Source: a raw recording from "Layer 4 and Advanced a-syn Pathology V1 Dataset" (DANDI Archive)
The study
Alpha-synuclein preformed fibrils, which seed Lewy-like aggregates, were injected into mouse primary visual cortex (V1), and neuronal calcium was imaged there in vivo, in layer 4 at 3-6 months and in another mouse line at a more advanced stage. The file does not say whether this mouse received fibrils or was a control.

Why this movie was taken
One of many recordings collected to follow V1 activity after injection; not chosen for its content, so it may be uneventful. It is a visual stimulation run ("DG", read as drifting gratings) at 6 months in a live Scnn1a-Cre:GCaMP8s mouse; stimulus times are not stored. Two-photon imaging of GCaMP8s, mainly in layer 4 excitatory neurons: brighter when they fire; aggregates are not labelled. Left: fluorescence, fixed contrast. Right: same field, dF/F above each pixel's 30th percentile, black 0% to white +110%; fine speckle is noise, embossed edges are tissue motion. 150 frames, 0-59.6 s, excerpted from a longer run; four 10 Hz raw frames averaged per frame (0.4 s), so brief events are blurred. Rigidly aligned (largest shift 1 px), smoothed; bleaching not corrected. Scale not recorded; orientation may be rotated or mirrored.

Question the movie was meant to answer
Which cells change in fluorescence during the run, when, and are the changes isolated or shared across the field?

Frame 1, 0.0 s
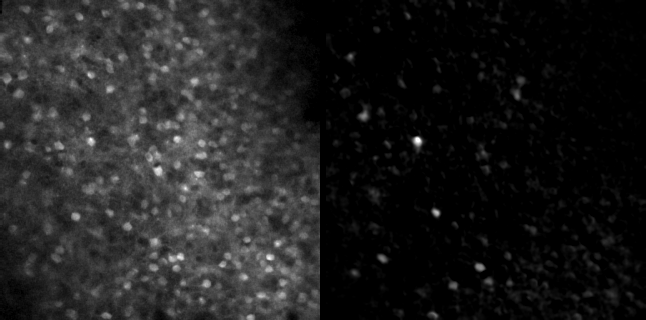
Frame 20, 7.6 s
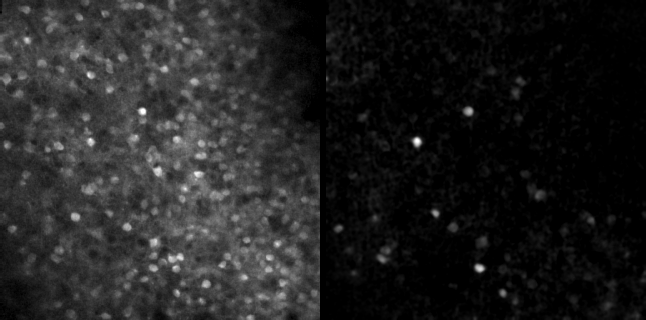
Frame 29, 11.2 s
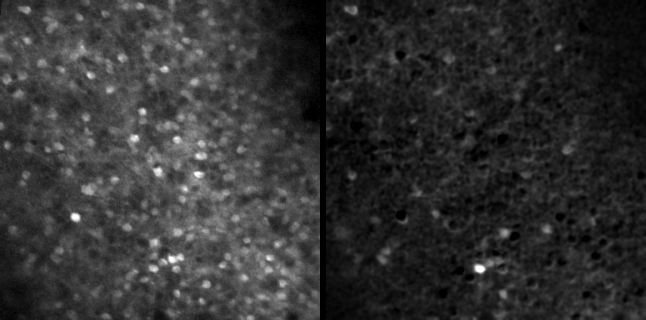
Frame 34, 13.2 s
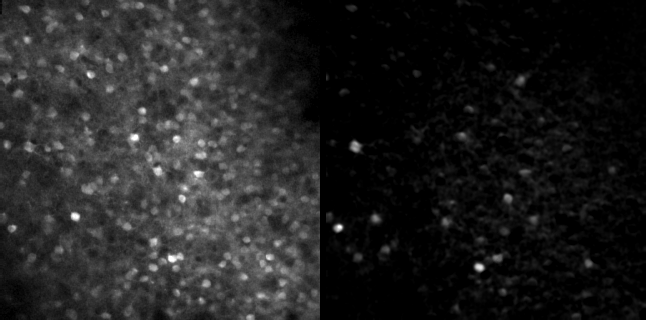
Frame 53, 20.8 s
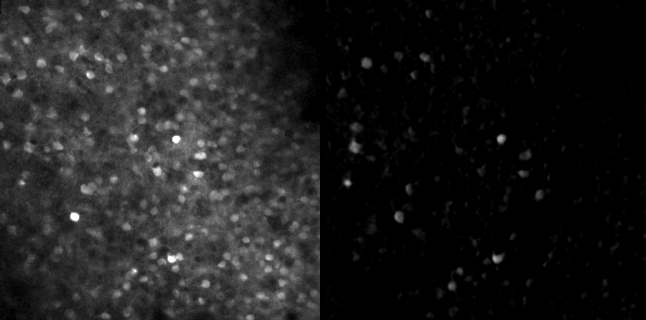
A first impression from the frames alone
Neuropil calcium signal carries a 4 s rhythm although no stimulus times are stored. Earlier analysis in the notes found a 4.0 s period holding about 16% of neuropil variance. It also appears in three other grating runs, is nearly absent from two spontaneous runs, and is not present in sideways motion. A fixed visual trial cycle is the simplest inference, so the hidden stimulus clock may be recoverable from the tissue. Individual somata follow the rhythm only weakly, which is the unexplained part.

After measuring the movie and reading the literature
Hidden 4-second visual cycle shows in cortical tissue
In all four visual-stimulation movies examined, from three mice, the whole patch of visual cortex brightens and dims every 4 seconds, most likely following the unrecorded stimulus schedule, and neither of two no-stimulus movies shows the rhythm.

No stimulus log, photodiode, axial reference or full-rate run is available, so the cause of this rhythm is inferred; the rhythm itself is seen.

Layer 4 of visual cortex receives thalamic input, so repeated stimuli should make its dense mesh of labelled dendrites and axons brighten once per presentation. The neuropil mean has its largest spectral component at 4.0 s: 13.6% of variance, about 16% with harmonics, 3.7% in amplitude. One minute of this movie proves little (any-bin p=0.53). The repeats do: the same bin is first in 4 of 4 grating runs from three mice, and ranks 37th and 24th in 2 of 2 spontaneous runs, one from this mouse. A 3.5% rhythm added to those spontaneous traces would have ranked first in 100% and 83% of trials, though a 2% rhythm could be missed. Identical averaging and excerpting of spontaneous clips did not produce it.

Lateral motion does not carry it. Monitor light would also follow a stimulus. In mouse 1305 nearly half the rhythm behaves as a local additive offset, but so does non-rhythmic activity there; in the other two mice that share is 0.11-0.17, and amplitude and phase vary across the field. Stimulus-locked focus movement cannot be excluded.

Individual somata were said to follow only weakly. With plain neuropil subtraction 42/220 cells in this movie respond positively, but that correction proved too small. With a fitted correction, 13 respond positively and 17 negatively. Still, 55/220 cells carry variance locked to the cycle, and 98/237, 36/187 and 57/202 in the other grating runs, against 12/230 and 7/231 without stimulation. So a minority of cells follows the cycle in its own way. Slow drift hides it, and averaging cells raises it. Whether stimulus selectivity explains the variety is untested, and the mixed signs in mouse 1305 would also fit focus change.

The clock is only partly recoverable. The period is steady, but phase differs among runs on the raw-frame count. Onset, orientation, on versus off, and an 8 s superstructure remain unknown.

Grating-driven neuropil that is more reliable than somata is known in layer 2/3 (PMC5519560), and stimulus-driven neuropil in Scnn1a-Cre layer 4 (PMC6971207). The record gives no timing, no source paper was found, and injection status is unknown, so nothing bears on synuclein.

Verdict: a repeatable rhythm, probably the ordinary stimulus-locked response of visual cortex, useful for reanalysis but not new biology.

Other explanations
1. Chance spectral peak. For: any-bin p is 0.53, 0.36, 0.32 in three of four runs. Against: same bin first in 4/4 DG runs, 0/2 spontaneous; cell fold specific to 10 frames. Under 1%.

2. Monitor light reaching the detector. For: would be absent in spontaneous runs; within-block additive share of the 4 s amplitude 0.49 and 0.43 in mouse 1305; relative amplitude falls with brightness there (4.7% to 2.5% in the main movie); negative residual cells in 1305 are what an additive leak would give (inference). Against: non-rhythmic fluctuation in the same movies has the same additive share (0.49, 0.56), as do spontaneous runs in part (0.30, 0.43); 0.11 and 0.17 in 1101 and 1085; darkest valid pixels carry fewer counts (main 5.0 against 12.5); block phase varies by tens of degrees; positive residual cells exist. About 8% as main cause; a part in mouse 1305 is not excluded.

3. Stimulus-locked focus movement. For: mixed-sign residual cells in mouse 1305 (13 positive/17 negative; 30/33), as focus change would give; sharpness correlates at -0.76 with neuropil. Against: sharpness also follows brightness in spontaneous runs (-0.57, -0.79); little lateral motion at 4 s; positives exceed negatives in 1085 (38/12) and slightly in 1101 (16/10). No axial reference. About 10%.

4. Stimulus-locked arousal, pupil or locomotion. Not testable; may add to the main explanation.

5. Scanner, laser, averaging or excerpting. Spontaneous runs processed identically lack it. Under 1%.

6. Intrinsic oscillation. Same exact period in three mice and none without stimulation argue against. About 1%.

7. Alpha-synuclein effect. Injection status unknown; no evidence.

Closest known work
Nearest: PMC5519560 (opened at passages). Mouse V1 layer 2/3, OGB and GCaMP6s: neuropil responds to moving gratings, more strongly and reliably than somata, coherent over at least 200 um. Same: field-wide visually driven neuropil, steadier than single cells. Differs: layer 2/3, known stimulus times, no synuclein.

PMC6971207 (opened at passages): stimulus-driven neuropil calcium from Scnn1a-Cre layer-4 neurons in V1. Differs: phase-reversing gratings for neuropil, one-photon endoscopy, familiarity effect.

PMC8643497 (opened at passages): fibrils injected into striatum, two-photon awake somatosensory cortex, more spontaneous and whisking-related activity. Differs: area, injection site, no grating cycle.

PMC11507930 (opened): GCaMP, visual cortex and grating had no match in it.

Left as new: only that the 4 s trial period of these public files can be read blind from layer-4 tissue.

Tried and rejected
My first reading that 19-29% of somata respond positively, nearly all in one direction, and that this speaks against focus: withdrawn, because 1.0x subtraction leaves neuropil behind and a fitted slope removes the predominance in mouse 1305.

Stimulus onset tied to imaging frame count: rejected. Ordered stimulus sequence from trial-pattern correlation: dominated by drift; after drift removal some pairs beat a shuffle null, but so did pairs in spontaneous runs. Sharpness as focus control: confounded with brightness. 8 s alternation: inconclusive. Light leak: not favoured, not excluded for mouse 1305.

Processing: four-frame averaging and the 60 s excerpt place 4 s exactly on a Fourier bin (15 cycles), which sharpens but cannot create it; the spontaneous clips have the same length and averaging and lack it. Aliasing of a rhythm near 2.25 or 2.75 Hz is possible in principle and is reduced, not excluded, by averaging; the raw 10 Hz run would settle it. The 11-frame drift filter favours periods near 4 s, but the same filter gives 0.007-0.009 in spontaneous runs. The dF/F panel was not used.

